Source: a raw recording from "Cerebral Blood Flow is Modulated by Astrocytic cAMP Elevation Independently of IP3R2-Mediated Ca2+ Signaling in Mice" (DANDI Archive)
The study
The authors ask whether a rise in astrocyte cAMP changes brain vessel diameter, and whether this needs calcium release through IP3R2. bPAC, a bacterial enzyme that makes cAMP under blue light, is expressed in mouse cortical astrocytes by AAV.

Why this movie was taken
It is one of many recordings comparing IP3R2 knockout and wild-type mice after a blue-light pulse; it was not chosen for what it shows and may be uneventful. An awake male knockout, 15 weeks, is filmed over somatosensory cortex with a one-photon macroscope. Left: fluorescence of Pink Flamindo in astrocytes (brighter when cAMP rises); vessels are dark, single cells unresolved. Right: smoothed brightness change from the first 18 s, -12% (black) to +12% (white), mid-grey none. The clip runs 0 to 119.2 s, 150 frames 0.8 s apart, each averaging 4 raw frames; it is an excerpt of a longer recording. Blue light is on from 18.9 to 19.9 s; the even flash then is light leaking into the camera. Blood volume, movement and bleaching also alter brightness; motion and bleaching are uncorrected. Scale not recorded.

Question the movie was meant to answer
Does brightness over the cortex or its vessels change after the blue-light pulse in a mouse lacking IP3R2, and if so when, where and in which direction?

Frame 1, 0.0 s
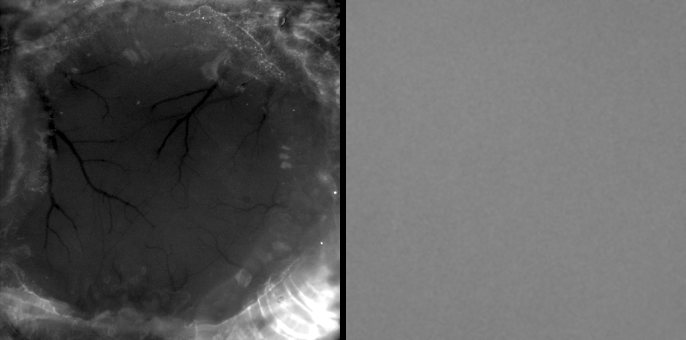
Astrocytes fill the cortex beneath this window, and their endfeet wrap the vessels that supply it. In astrocytes, Gs-coupled receptors such as those for noradrenaline normally raise cAMP, while Gq-coupled receptors release calcium from the endoplasmic reticulum, largely through IP3R2. Both pathways have been proposed to influence vascular tone, which smooth muscle and pericytes ultimately set. Here bPAC will bypass the receptors, making cAMP from ATP inside astrocytes when blue light arrives. Because this mouse lacks IP3R2, any vessel response that persists could not depend on calcium release through that channel.

The cortex is now at rest, about 19 s before the pulse. Pink Flamindo gives a dim, fairly even glow, the pooled signal of many unresolved astrocytes plus some background. Branching surface vessels cross it as dark trees because blood lacks the sensor and haemoglobin absorbs light; arteries and veins cannot be told apart from this frame alone. The much brighter rim is probably autofluorescent tissue and material at the window's edge, not high cAMP. The change map is nearly uniform and close to zero, with no vessel pattern, so neither cAMP nor blood volume departs detectably from its baseline average in any one region.

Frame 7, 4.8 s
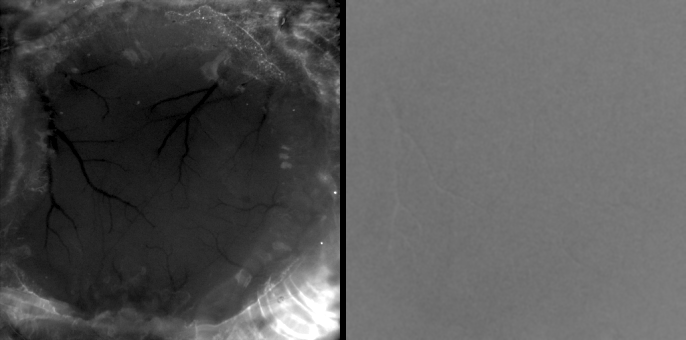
The cortical vessels are already changing on their own, about 15 s before the blue light, so bPAC activation cannot be the cause. From about 3.2 s the large dark trunk and its branches along one side of the window turn slightly brighter than baseline. A second branching tree, barely visible in the fluorescence view, darkens, most clearly at 4.0 s, and has largely faded by 4.8 s while the first tree stays faintly bright.

Darkening along a vessel fits more absorbing blood, so the second tree may be arteries that briefly dilated. The brightening trunk could be a vein holding less blood or better-oxygenated blood. In awake mice, small movements or arousal commonly cause such swings, but behaviour is not shown here. Opposite signs in the two trees argue against a simple sideways shift, though a brief pressure or focus change remains possible.

The tissue between vessels dims only slightly, with no local sign of a cAMP rise. This spontaneous activity is the background against which any response to the pulse must be judged.

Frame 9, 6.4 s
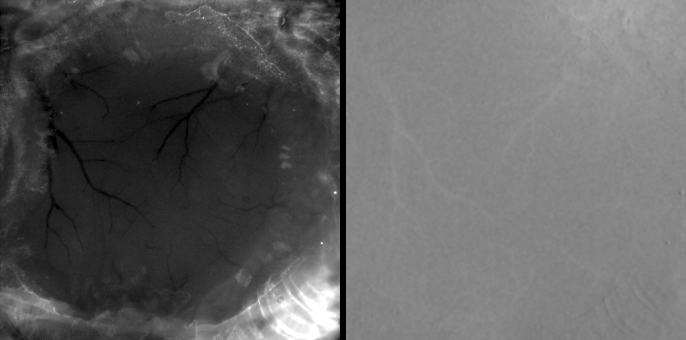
The two large, dark vessel trees now brighten together, still more than 12 s before the pulse. The trunk along the side of the window leads at 5.6 s, and the central tree follows more clearly by 6.4 s, when the tissue between vessels has also moved from slightly below baseline to roughly 1% above it. Because they change alike, both may be veins carrying less, or better-oxygenated, blood. Venous oxygenation typically rises after arterial dilation, so this could follow the earlier darkening of the other tree, though the order alone does not prove it.

Movement probably contributes. By 6.4 s, paired light and dark edges mark bright specks and folds at the rim, showing a small displacement, and the rim beside the central trunk brightens too. Since the vessels brighten before these edges appear, displacement may not explain everything. A broad gain that includes tissue outside the cortex is poor evidence for an astrocytic cAMP rise.

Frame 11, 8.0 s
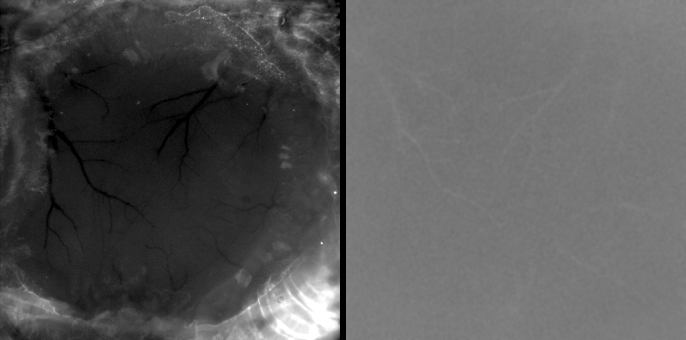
The cortex is still fluctuating without stimulation, about 11 s before the pulse, and nothing here points to an astrocytic cAMP signal. The small displacement holds through 7.2 s and has mostly reversed by 8.0 s, so the window is almost back in its resting position. Over the same time the tissue between vessels drops by about 1.5%, from slightly above baseline to nearly 1% below it. The rim near the bright corner dims only about half as much, so a shared change of focus or illumination may explain part of the fall but probably not all of it. More blood in the tissue's unresolved microvessels would absorb light and dim it.

Both vessel trees weaken at 7.2 s but stay brighter than their surroundings, and by 8.0 s a side branch and several smaller vessels have joined them. The network therefore stands out most widely once the displacement is nearly over, which displacement alone does not explain. If the dark trees are veins, they may carry less, or better-oxygenated, blood while the tissue's microvessels fill. In awake mice, locomotion lowers haemoglobin in the large draining veins before it rises within the cortex (PMC11931294). A small movement with a blood response behind it is therefore a plausible reading, though behaviour is not shown.

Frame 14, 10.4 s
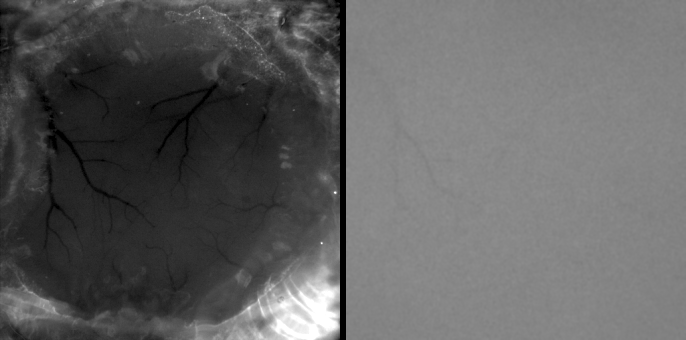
The cortex's large vessels reverse their spontaneous swing, still more than 8 s before the pulse, so bPAC cannot be the cause. Both trees remain brighter than their surroundings at 8.8 s. By 9.6 s the side trunk's lower branches have turned slightly dark, while the central tree and a small upper vessel keep a faint brightness. At 10.4 s the central tree has blended into its surroundings and only the side trunk and some branches stay faintly dark.

If these are veins, as suggested earlier, the trunk may be refilling or carrying less oxygenated blood, and the staggered timing could mean that neighbouring territories drain out of step. A small focus change or tilt could do the same; no new paired edges point to a sideways shift.

Meanwhile the tissue climbs from slightly below baseline to slightly above it. This rise is broad, extends over the rim and is about as large as the earlier swings, so it is not evidence of rising astrocytic cAMP. It also exaggerates how dark the trunk looks.

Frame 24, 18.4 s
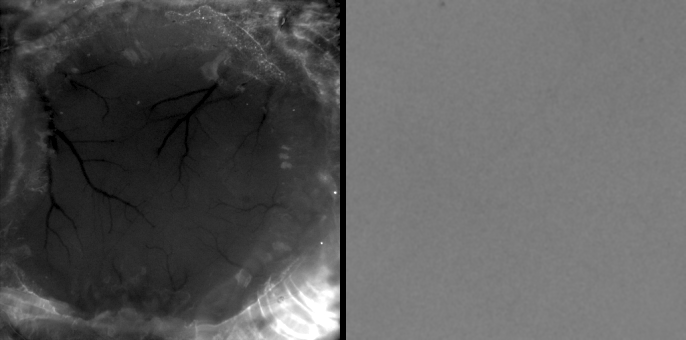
The cortex enters the pulse near its resting baseline, after more faint vessel swings that occur without bPAC activation. The central tree joins the side trunk in darkening at 11.2 s, and both remain darker than their surroundings at 12.0 s, together with thinner vessels, while the tissue dips to about baseline. These lines belong to the same dark network as before; the thin, possibly arterial tree that darkened at 4.0 s does not take part. The contrast is lost by 12.8 s. At 16.0 s both large trees darken again, stay faintly dark for about two seconds, and the side trunk has faded by 18.4 s.

Darkening could mean more, or less oxygenated, blood in what may be veins, so the trees may be refilling after their earlier brightness. A brief pressure or focus change would also alter both trees at once. Because the probable arteries stay quiet here, these swings need no new arterial dilation.

By 18.4 s, with no flash yet, the tissue sits just below baseline, with no regional pattern suggesting an astrocytic cAMP change. A convincing response to light must be larger or longer-lasting than these swings, which last two to three seconds and change vessel contrast by less than half a percent.

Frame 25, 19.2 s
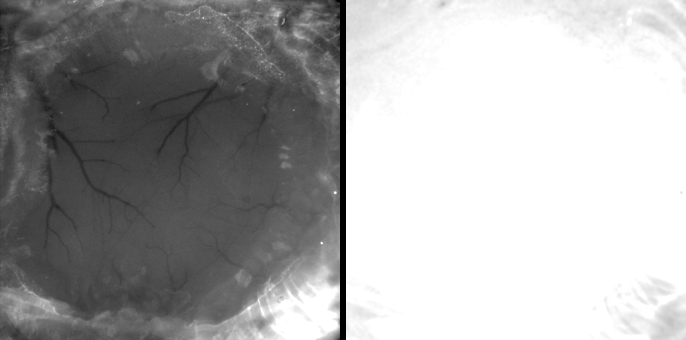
Blue light has now reached the cortex and should be switching on bPAC, so astrocytes expressing it are probably starting to convert ATP into cAMP. In other work, bPAC's active state outlasts the light by several seconds or more, so a one-second pulse can keep raising cAMP after it ends. Nothing in this frame measures that production: the brightness jump is mainly blue light leaking into the camera.

The vessels support this reading. Blood lacks Pink Flamindo, yet the dark trees lift along with the tissue around them, all within one 0.8 s step. The bright rim changes proportionally least, as expected when a roughly even amount of light is added to everything.

The change map is saturated across nearly all of the cortex, so a small sensor rise or an early vessel response would be hidden. The vessel trees keep the same layout, with no obvious calibre change at this resolution. Any real response must be judged once the light is off.

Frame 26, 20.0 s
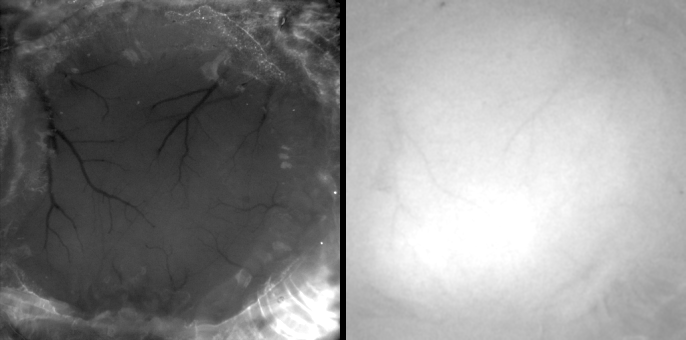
The cortex is leaving the flash, and astrocytic cAMP may be starting to rise, but this frame cannot yet separate the sensor from the light. The gain is now graded, at or above 12% in the lower central cortex and smaller toward the edges. Stronger bPAC activation where blue light is most intense could produce this, as could uneven residual light. The frame probably averages in the pulse's last fraction of a second, since the 18.4 s frame showed no flash despite light from 18.9 s. The rim also remains several percent up, which astrocytes cannot explain.

The side trunk and central tree brighten less than the tissue beside them. Evenly added light would lift dark vessels proportionally more, so fluorescence from the tissue may contribute, either Pink Flamindo reporting cAMP or signal excited by blue light. More absorbing blood could also darken the trees, but their calibre looks unchanged. A gain lasting through light-free frames would favour cAMP.

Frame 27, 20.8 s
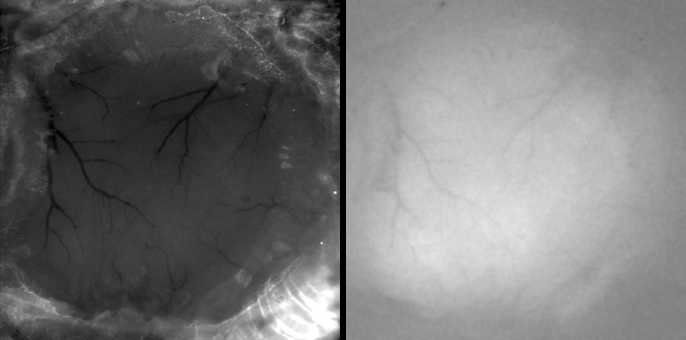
Astrocytes across the exposed cortex are now probably reporting raised cAMP, made by bPAC during the pulse and sensed by Pink Flamindo. With the blue light off, the rim falls back to between 0 and 3% above baseline, while the cortex keeps roughly 4 to 9%, well above the earlier spontaneous swings. The gain still peaks in the lower central cortex, as expected where light or expression is strongest, and its spread follows the cortex rather than the whole field. The overall drop since 20.0 s is mostly lost leak light, not falling cAMP.

The side trunk gains about 1.2% less than the tissue beside it and the central tree about 0.7% less, a larger gap than in any swing before the pulse. That fits blood lacking the sensor; no calibre change is evident, so this is not evidence of dilation. One caution is that blue light alone can brighten mApple-based sensors. For the mApple-based sensor RdLight1 this decays with a time constant of about half a second (PMC11095934). Pink Flamindo is also built from mApple, but in cultured cells without bPAC blue light raised it little (PMC5544736). A gain that lasts for seconds from here would favour cAMP.

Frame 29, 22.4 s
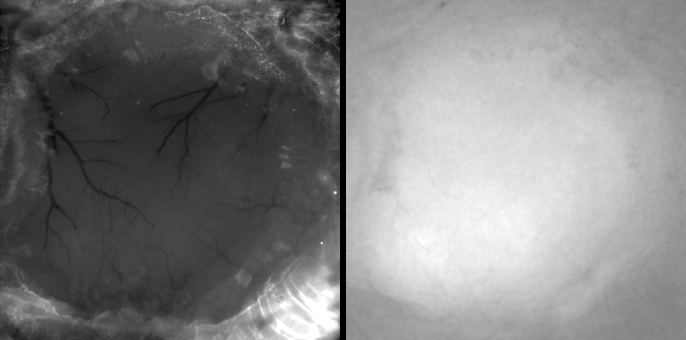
Astrocytes probably hold raised cAMP about 2.5 s after the light ended, and may still be accumulating it, as expected if bPAC stays active into the dark. The cortical gain climbs through 21.6 s to roughly 5 to 11% by 22.4 s, highest in its lower part. Leaked light cannot explain a rise in darkness, and photoswitching should be fading. The rim gains less, about half a percent to nearly two percent, so part of the climb may be scattered fluorescence or a shared drift, but a gain held for seconds favours Pink Flamindo reporting cAMP.

The vessel trees look fainter in the change map, and the central tree nearly catches up with its surroundings by 22.4 s. The side trunk does not: it still gains about 0.7% less than the tissue beside it. Blood lacking the sensor should leave such a lasting gap, partly filled by fluorescence scattered from the tissue around and below the vessel. The partial closing of the gap since 20.8 s is the size of the blood or focus swings seen before the pulse, so the two effects are probably superimposed. The dark trees keep their calibre at this resolution, so there is no clear dilation or constriction yet.

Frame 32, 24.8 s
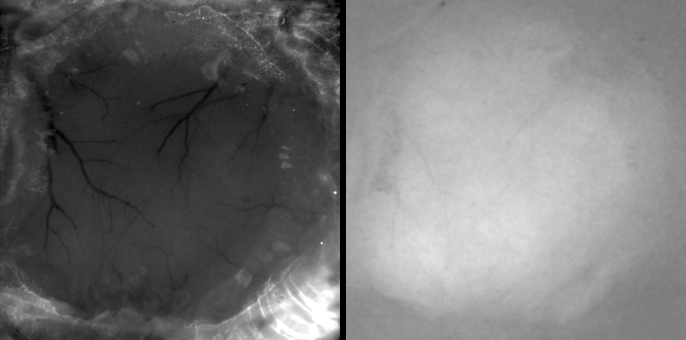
Astrocytes probably still hold raised cAMP about 5 s after the pulse, while a small movement of the animal or window disturbs the signal. Faint edges along folds in the rim at 23.2 and 24.0 s mark a brief sideways displacement of the same direction and size as the one at 6.4 s, before any light. Bright material along the upper rim lightens with it and falls back by 24.8 s. The cortical gain stays high at 23.2 s, eases at 24.0 s and has lost about 2.4% by 24.8 s, to roughly 3 to 8%.

The tissue also dipped within two seconds of the earlier displacement, so this loss is better read as part of a movement episode than as cAMP breakdown. More blood in the tissue's microvessels could dim it, and focus or illumination could too, because the rim drops as well. Most of the excess of cortex over rim remains. Some of the growth to 22.4 s may belong to the same episode, so continued accumulation is not secure.

The side trunk keeps gaining about 1% less than its surroundings and the central tree about half a percent less. Blood without sensor would do this while the tissue glows more, and no calibre change is evident.

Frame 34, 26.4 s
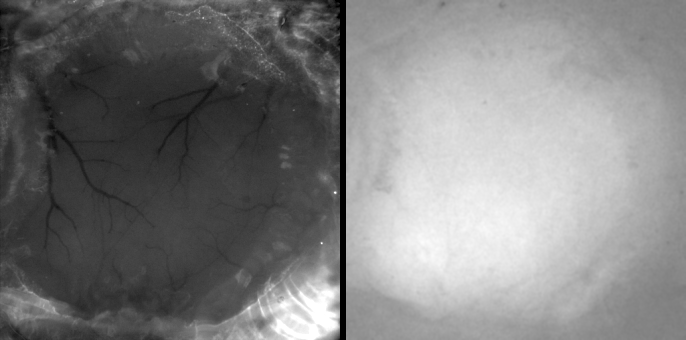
The cortical vessels show the clearest change since the light ended, but it is probably tied to the movement rather than to cAMP. At 25.6 and 26.4 s the central tree, the side trunk and finer vessels across the window all brighten relative to their expected lag. The central tree draws level with the tissue, and the side trunk loses about half its gap. This comes about two seconds after the displacement at 23.2 to 24.0 s, when the window is back in place, and repeats the network brightening at 8.0 to 8.8 s that followed the displacement before the pulse. If these are veins, they may briefly hold less, or better-oxygenated, blood. The thin, probably arterial tree darkens very faintly at 26.4 s, far less than at 4.0 s. The vessels show no evident dilation or constriction.

Astrocytes probably still hold raised cAMP about 6.5 s after the pulse. The cortical gain edges up at 25.6 s and climbs at 26.4 s to roughly 5 to 11%, recovering the loss seen at 24.8 s and staying highest in the lower cortex. The rim rises less, so the excess of cortex over rim widens. This is mainly recovery from the dip; continued accumulation is possible but not secure. Photoswitching alone should not persist this long.

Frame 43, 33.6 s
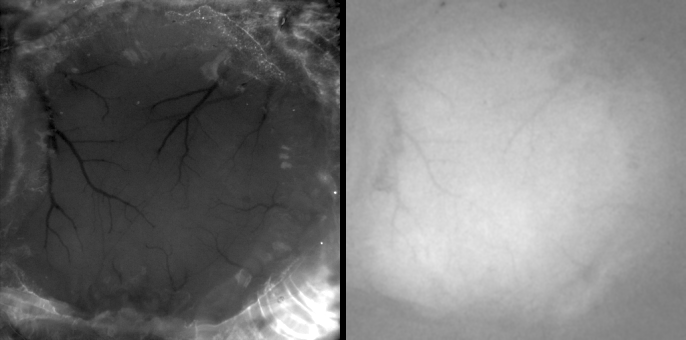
Astrocytes probably hold their raised cAMP near its highest level around 28 s, then begin to lose a little by 33.6 s, with breakdown by phosphodiesterases drawing level with and then edging ahead of bPAC's output, though neither is measured here. The cortical gain averages about 8% at 28.0 s, hovers near 7% from 29.6 to 32.8 s and slips to about 6.5% by 33.6 s, always highest in its lower part and well above the rim. Persistence almost 14 s after the pulse favours Pink Flamindo reporting cAMP over fast-fading photoswitching. Part of the small loss may be shared, because the rim dims slightly too.

The vessel trees now lag the tissue throughout. The side trunk gains about 1.2% less than its neighbours at 28.8 s, about 0.7% less at its weakest from 30.4 s, and about 1.1% less at 33.6 s; the central tree's gap is smaller. A lag of roughly a tenth of the tissue gain, present in every frame, is what blood without sensor should give when the tissue around it brightens. Swings of a few tenths of a percent ride on top, as before the pulse, and could be blood content, oxygenation, or small pressure or focus changes. No calibre change is evident, so the lag is not evidence of a vessel response.

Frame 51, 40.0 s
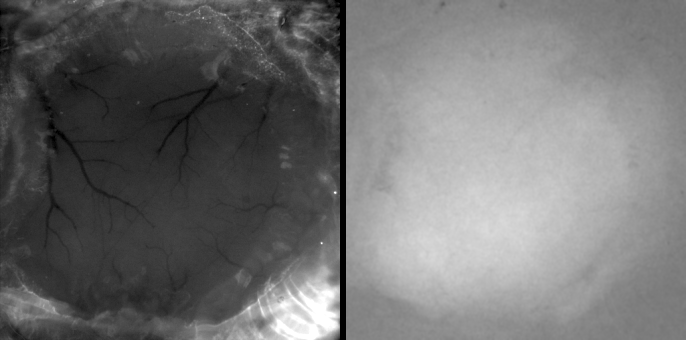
Astrocytes probably keep losing their raised cAMP by about 20 s after the pulse, as bPAC relaxes to its dark state and phosphodiesterases outpace synthesis. From 34.4 to 40.0 s the cortical gain falls fairly steadily, from about 6.5 to 5.3% on average, and remains highest in the lower part at 7 to 8%. The rim loses roughly half a percent to one percent over the same time, so bleaching, focus or illumination could account for a good share of the decline. More blood in the tissue's microvessels, absorbing light, could add to it.

The side trunk and central tree continue to gain less than their surroundings in every frame. The trunk's gap is about 1.1% at 34.4 s, 0.7% at 36.0 s, 1.0% at 37.6 s and 0.65% at 40.0 s. The central tree's gap shrinks gradually from about 0.7 to 0.45%. The underlying lag narrows along with the tissue gain, as sensor-free blood predicts, and the smaller ups and downs resemble the swings before the pulse. Fuller or less oxygenated veins, or movement, could produce those swings. With no calibre change evident, neither part establishes a vessel response to cAMP.

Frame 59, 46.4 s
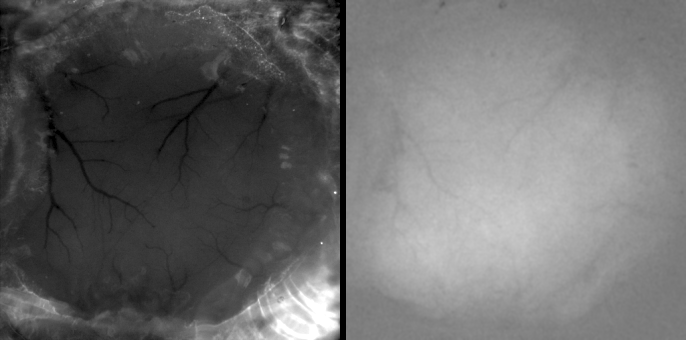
Astrocytes probably keep losing cAMP slowly while remaining above rest about 26 s after the pulse. The cortex holds near 5% until 45 s, then slips to about 4% on average by 46.4 s, or roughly 2 to 6% across its area, still highest in its lower part. The rim, already near baseline except along one margin, changes less, which fits falling Pink Flamindo signal, though bleaching or more light-absorbing blood in the tissue could contribute.

The large vessels continue to gain less than the tissue, and a fresh swing deepens the gap. The side trunk lags by about 0.6% at 40.8 to 41.6 s, 0.9% from 42.4 s and 1.0% at 46.4 s. The central tree goes from about 0.1 to 0.6%, and a branching vessel on the far side darkens faintly with them. Blood's lack of sensor explains the standing lag but not this deepening, because the tissue gain shrinks meanwhile. Fuller or less oxygenated veins could cause the extra few tenths of a percent, which is no larger than the swings before the pulse. The lines lack bright partner edges, arguing against a sideways shift, but not a focus change. No calibre change is evident, so a link to cAMP is unproven.

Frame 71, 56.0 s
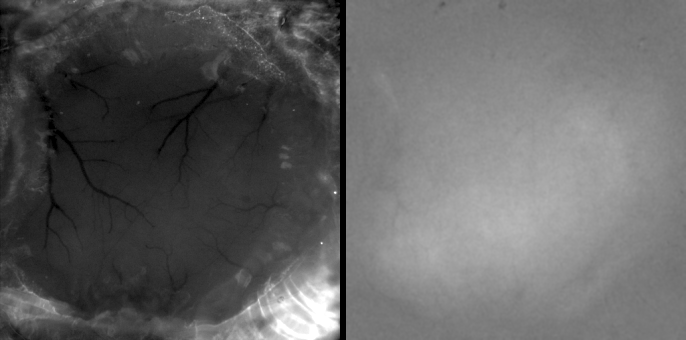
Astrocytes probably continue to clear cAMP, with phosphodiesterases outpacing whatever synthesis remains 36 s after the pulse. The cortex stays near 4% until about 50 s, then dims in small, uneven steps to roughly 1 to 4% above baseline by 56.0 s. The remaining gain is concentrated in the lower cortex, where it was strongest from the start, and along the far side. The far side began as one of the weaker regions and now stands well above the upper cortex, so it is losing signal more slowly. Slower local clearance by phosphodiesterases could do that, as could regional differences in blood volume or bleaching. The rim also slips, to about half a percent to one percent below baseline, so bleaching or a shared drift contributes. The cortical excess over the rim still shrinks, as expected if Pink Flamindo is reporting less cAMP.

The vessel trees still lag the tissue, but less than before. The side trunk's gap is about 0.4% at 48.0 s, 0.8% at 51.2 to 52.8 s, 0.3% at 54.4 s and 0.6% at 56.0 s, while the central tree's is near 0.2%. The shrinking lag follows the shrinking tissue gain, as sensor-free blood should, with recurring blood or focus swings on top. No calibre change is evident.

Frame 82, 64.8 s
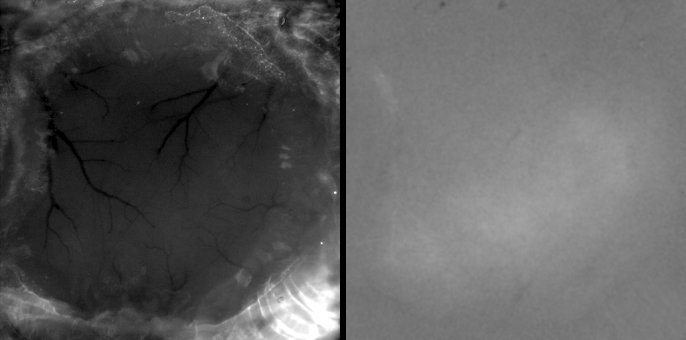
Astrocytes have probably cleared most of their extra cAMP by about 45 s after the pulse, with phosphodiesterases still outpacing any remaining bPAC synthesis. The cortex holds nearly steady until 57.6 s, then dims in small, uneven steps to at most 2 to 3% above baseline in its lower part and along the far side. The upper cortex is now close to baseline, and the rim about 1% below it. The surviving gain no longer keeps the pattern of the original rise: the far side, once weaker than the lower cortex, has become as bright as it. That points to regionally slower loss there, by clearance, bleaching or blood volume. Uncorrected bleaching could also hide some remaining cAMP and make clearance look more complete than it is.

The large vessels now come close to the tissue around them. The side trunk's lag almost closes at 60.8 s, when its branch looks faintly bright, reopens to about half a percent by 64.0 s and narrows again by 64.8 s. The central tree is nearly level with its surroundings from 60.8 s, apart from a brief lag at 64.0 s. A bright strip along the upper end of the side trunk, clearest around 60.8 to 63.2 s, is probably a stretch of the trunk or its margin that gained little signal and so has little to lose. No calibre change is evident.

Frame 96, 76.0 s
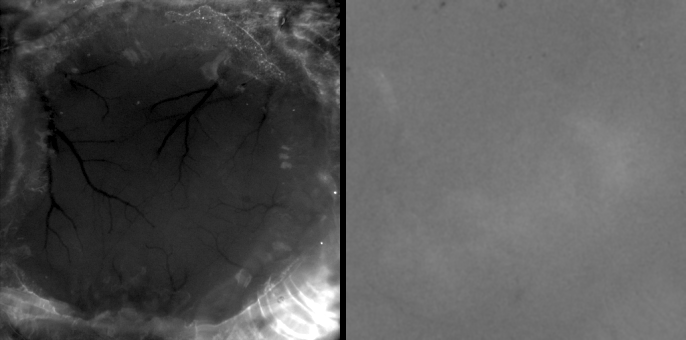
Astrocytes are probably close to resting cAMP about 56 s after the pulse, with little of bPAC's product left for phosphodiesterases to remove. The cortex briefly brightens slightly around 66.4 s, then dims unevenly until its lower part is slightly below baseline at 76.0 s. The far side stays nearly 1% above the rest of the cortex, but is itself back to about baseline. The upper cortex and much of the rim now sit 1 to 2% below baseline, so bleaching or a shared drift contributes, and the zero crossing cannot date the end of the cAMP signal. The vanishing excess of cortex over rim is the better evidence for clearance, though more light-absorbing blood could mimic it.

The vessel trees stop lagging the tissue as its gain disappears. The side trunk is level with its neighbours on average by 69.6 to 70.4 s and stays within about 0.2% of them to 76.0 s, while the central tree is level or very slightly brighter. This is the end of the relative darkness that followed the pulse, and it comes when sensor-free blood would predict, because there is no longer extra tissue fluorescence to fall short of. No separate vessel response is needed, and no calibre change is evident.

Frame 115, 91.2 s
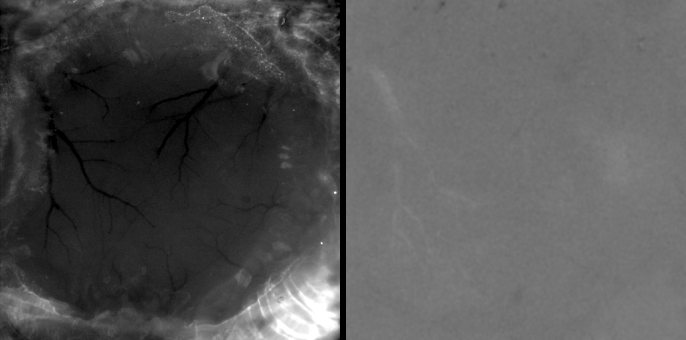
The cortex goes through another movement-linked swing, more than 60 s after the pulse, while astrocytes have probably finished clearing most of bPAC's cAMP. The side trunk brightens from 80.8 s and the central tree joins. A small sideways displacement then marks the rim, clearest at 82.4 s. By 84.0 s the tissue has dropped nearly 2%, and at 84.0 to 84.8 s the whole dark network, including fine vessels, stands out brighter than its surroundings. The same order followed the displacements at 6.4 s, before any light, and at 23.2 s. Veins briefly holding less, or better-oxygenated, blood while the tissue's microvessels fill would explain it; behaviour is not shown, and focus may add to it. The trunk turns faintly dark at 86.4 to 87.2 s and is bright again by 88.0 and 91.2 s. Calibre looks unchanged, so no lasting vessel response to cAMP is supported.

The lower cortex loses its last distinct gain, and by 91.2 s most of the cortex sits about 1% below baseline, much like the rim. cAMP below rest is possible but not needed to explain this, since uncorrected bleaching or drift would do it. The far side remains about half a percent above the rest. Slow local clearance could keep it so, but so could a regional difference in bleaching or blood volume.

